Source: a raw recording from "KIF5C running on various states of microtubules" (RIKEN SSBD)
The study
Cell-free experiments asking how binding of the motor kinesin-1 (KIF5C) affects the lattice spacing of GDP microtubules. Despite the project title, the fluorescence clips are not described as motility assays.

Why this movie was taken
It is one of four successive acquisitions of one field, showing either microtubule speckles or monomeric KIF5C (K351) around a washout of the motor; they are not independent replicates. This is the second, begun 1 min 52 s after the first began, and is labelled as before washout. GDP microtubules are in a flow chamber. Grey is fluorescence in the kinesin channel (dye unknown); the microtubule channel is not shown. Imaging is probably TIRF (inferred from the record). When KIF5C was introduced, its concentration, the nucleotide, the protein's source species and microtubule polarity are not recorded. Single panel, 4 frames about 5 s apart, 0 to 14.6 s, 50 ms exposures; 0.06 µm per pixel, so the field is about 31 µm wide. The stage visited other positions between frames and frames are not registered, so whole-field shifts may be instrumental. The clip was lightly smoothed and shown at one fixed contrast set for it alone, so brightness cannot be compared with the other clips.

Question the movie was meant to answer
Where is the KIF5C signal in this field before washout, and does its distribution change over these few frames?

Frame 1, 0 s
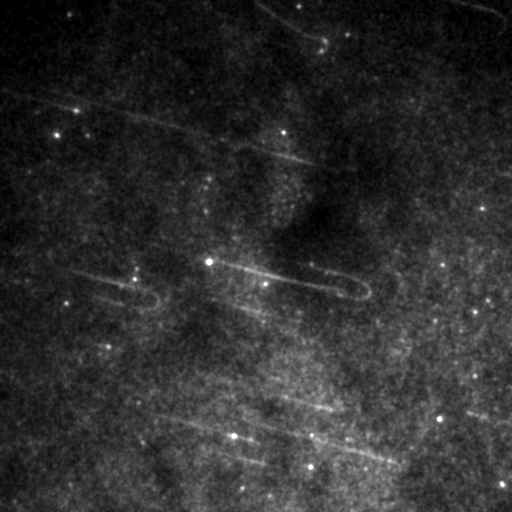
KIF5C is already bound along filaments before washout. Its signal traces long thin lines that are almost certainly the GDP microtubules, although their own channel is not shown. Each is a hollow tube of tubulin dimers, and a kinesin-1 head docks on one dimer, about every 8 nm along a protofilament. Nucleotide in the head sets how tightly it holds. K351 is monomeric, so it cannot step hand over hand and serves here as a lattice-binding protein. Other work shows that statically bound kinesin-1 lengthens the compact GDP lattice by about 0.16 nm per dimer [PMC10022682]. The experiment asks how motor binding affects that spacing and, after washout, what happens once motor is removed.

Most filaments lie nearly parallel, probably aligned by flow, but at least two turn back as hairpins and one at the top ends in a tight hook. The central hairpin bends with a radius of only about 0.5 µm, tight for so stiff a polymer, so flow or surface attachment probably holds it. KIF5C follows the bends too. Just before that bend the outer arm forks into the hairpin and a second, straighter strand that soon ends, so this arm probably carries two overlapping microtubules. Signal is uneven along the filaments, which could mean such overlaps, patchy occupancy or segments lying at different heights in the presumed evanescent field. Compact bright spots, on and off filaments, are probably motor clusters or surface-stuck protein. The diffuse haze suggests free or nonspecifically adsorbed motor.

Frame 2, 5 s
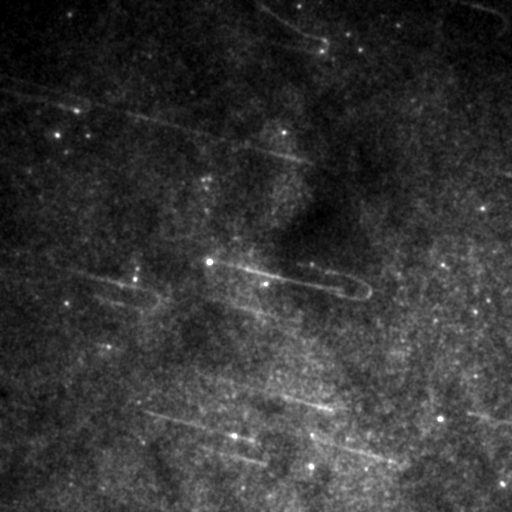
KIF5C stays on the same microtubules over these 5 s, but the system is not quite steady: the haze between filaments brightens by roughly 10 to 14% on this clip's scale. Isolated spots keep their brightness, so stronger illumination is unlikely, and more motor is probably gathering near or on the glass. The filament signal above that haze rises unevenly, most clearly on several lower microtubules and the bright stretch of the central hairpin, while other filaments hold level. This could be added binding or lattice settling closer to the surface. The central hairpin keeps its bend, so it is probably held at several points. The bright spots on filaments also stay put. That fits a monomer that cannot walk processively, although two frames cannot rule out rapid unbinding and rebinding.

Some loosely held stretches change the other way. The left hairpin's bend looks less crisp, and one lower microtubule loses about half the signal of its faint upstream stretch. A whole stretch dimming while its neighbours brighten suggests thermal bending away from the surface, within the presumed evanescent field, more than motor loss. Three new spots off the bright filaments, two of them near the top, are probably motor or aggregates landing on the glass.

A faint return strand now shows beside the top hook, making it a hairpin. A faint strand also shows beside the upper-left filament; it runs into the long filament, so it is probably part of a neighbouring microtubule.

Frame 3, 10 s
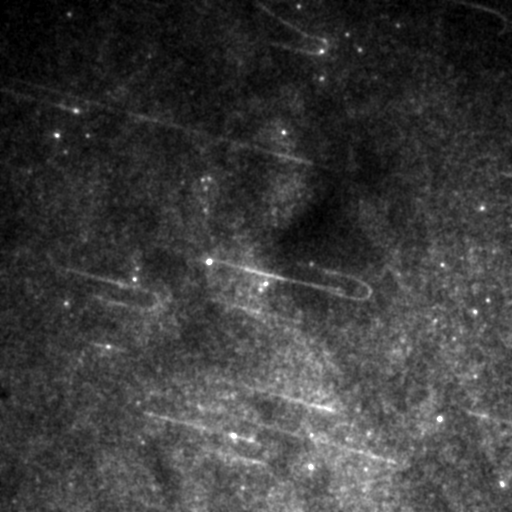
KIF5C keeps its distribution for another 5 s on the same microtubules while the haze between them brightens again, by a further 15% or so, so motor is probably still gathering near the surface. Filament signal above the haze rises only slightly overall and not everywhere. The central hairpin keeps its bend and its brighter stretch, and the main filament-associated spots have not advanced, again giving no sign of directed motor movement.

The loose stretches have partly reversed. The lower microtubule's missing upstream part is back to its original level, the left hairpin's bend is better defined, and the top hook's return strand is about twice as strong. Another lower microtubule can now be followed further upstream. Such quick recovery along a whole stretch favours thermal bending into and out of the presumed evanescent field, although rapid rebinding is not excluded without the microtubule channel.

Three more spots appear off the filaments: one below the top hook, one about 0.5 µm from an existing spot under the central hairpin, and a smaller one among the spots toward the right side of the field. They are probably motor or aggregates settling on the glass, and the three that arrived in the previous interval are still there.

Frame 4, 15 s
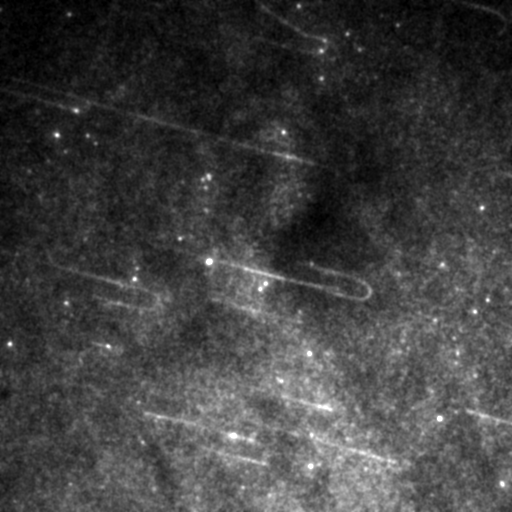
KIF5C still occupies the same microtubules at the end of the clip, and the haze has brightened again, to roughly 1.4 to 1.5 times its level at the start. Filament signal above the haze is also up, by about a quarter averaged over the traced stretches, but unevenly: in this interval the microtubule at the right edge and the end of the long upper filament brighten most. Isolated spots on the glass have not brightened, so motor is probably still building up near the surface and perhaps on some lattice, although segments settling closer to the glass would look alike. The main spots on filaments have not advanced measurably in 15 s, so the frames give no evidence of directed movement. They do not resolve single heads, so a persistent pattern could still hide rapid binding and release.

Stretches change in both directions at once. The central hairpin's return arm, faint near a spot that had looked detached, becomes continuous up to it, while a lower microtubule loses its upstream part and its neighbour below gains length. The top hook's return strand weakens again, which fits loose segments moving near the surface.

Several new bright spots appear away from the bright filaments, notably at the left edge and below the central hairpin, while spots from the earlier intervals remain. They are probably motor or aggregates settling on glass, so deposition continues. Any comparison with washout therefore starts from a baseline that is still rising.

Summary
KIF5C K351 heads decorate the GDP microtubules, and their signal traces filaments whose own channel is not shown. Each head can dock on a tubulin dimer. Other work shows that statically bound kinesin-1 can lengthen the compact GDP lattice [PMC10022682], but this clip does not measure spacing.

At 0 s, motor already marks nearly parallel filaments, including tightly bent hairpins; the central bend has a radius of about 0.5 µm. From 0 to 15 s it stays on the same filaments, and the main filament spots do not advance, as expected of a monomer that cannot walk processively or of stuck protein. The level is not steady: the haze between filaments brightens in every frame, to roughly 1.4 to 1.5 times its starting level, while isolated spots on the glass stay constant. Filament signal above the haze rises by about a quarter on average, unevenly. Motor is probably still gathering near the surface. Loose stretches also fade and return: one lower microtubule's upstream part halves at 5 s and recovers at 10 s, and the central hairpin's return arm, faint near its spot from 0 to 10 s, is continuous at 15 s. Thermal motion in and out of the presumed evanescent field probably explains this. New spots off the filaments accumulate at 5, 10 and 15 s, probably motor or aggregates settling on glass.

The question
Before washout, KIF5C lies along extended filaments, almost certainly microtubules, including their bends, and unevenly along their lengths. It also appears in compact spots on and off filaments and over a diffuse background. All four frames show this. The pattern of marked filaments holds over 15 s; the changes are a rising haze, an uneven rise on some filaments, faint stretches coming and going, and new off-filament spots.

The movie answers the question partly. Location is clear and the pattern is stable, but the amount of signal is not. Without the microtubule channel bare lattice cannot be identified, and four frames cannot separate stable binding from rapid exchange, or added binding from lattice settling nearer the glass. Washout lies outside this clip; in the later washout-labelled clip of this field the filament lines are no longer visible in the KIF5C channel, while spots and haze remain.

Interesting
1. The hairpin bends persist in all four frames and point the same way, so flow probably shaped them. Surface attachments may hold them, but in other work kinesin locked flow-bent GDP microtubules in a curve, and they recoiled straight when it was released [PMC12186500], so KIF5C might be locking these. Confidence is low. Test: record flow direction, then watch bends in the microtubule channel with and without motor, and in ADP versus nucleotide-free conditions.

2. Some segments stay brighter, notably the central hairpin's outer arm. In every frame this arm forks just before the bend into the hairpin and a short straight strand, so two overlapping microtubules are a good candidate. Denser KIF5C on a locally expanded lattice, or lattice closer to the glass, could also contribute. Test: take the ratio of motor to tubulin signal and compare it with local speckle spacing.

3. Off-filament spots keep arriving: three at 5 s, three at 10 s and at least four at 15 s, and none is lost within the clip. Nearly all have a matching spot in the washout-labelled clip some 20 minutes later, so they are firmly stuck. Aggregation or imperfect surface blocking is plausible, with moderate confidence. Test: image motor without microtubules, count bleaching steps, and repeat after clearing aggregates by centrifugation.

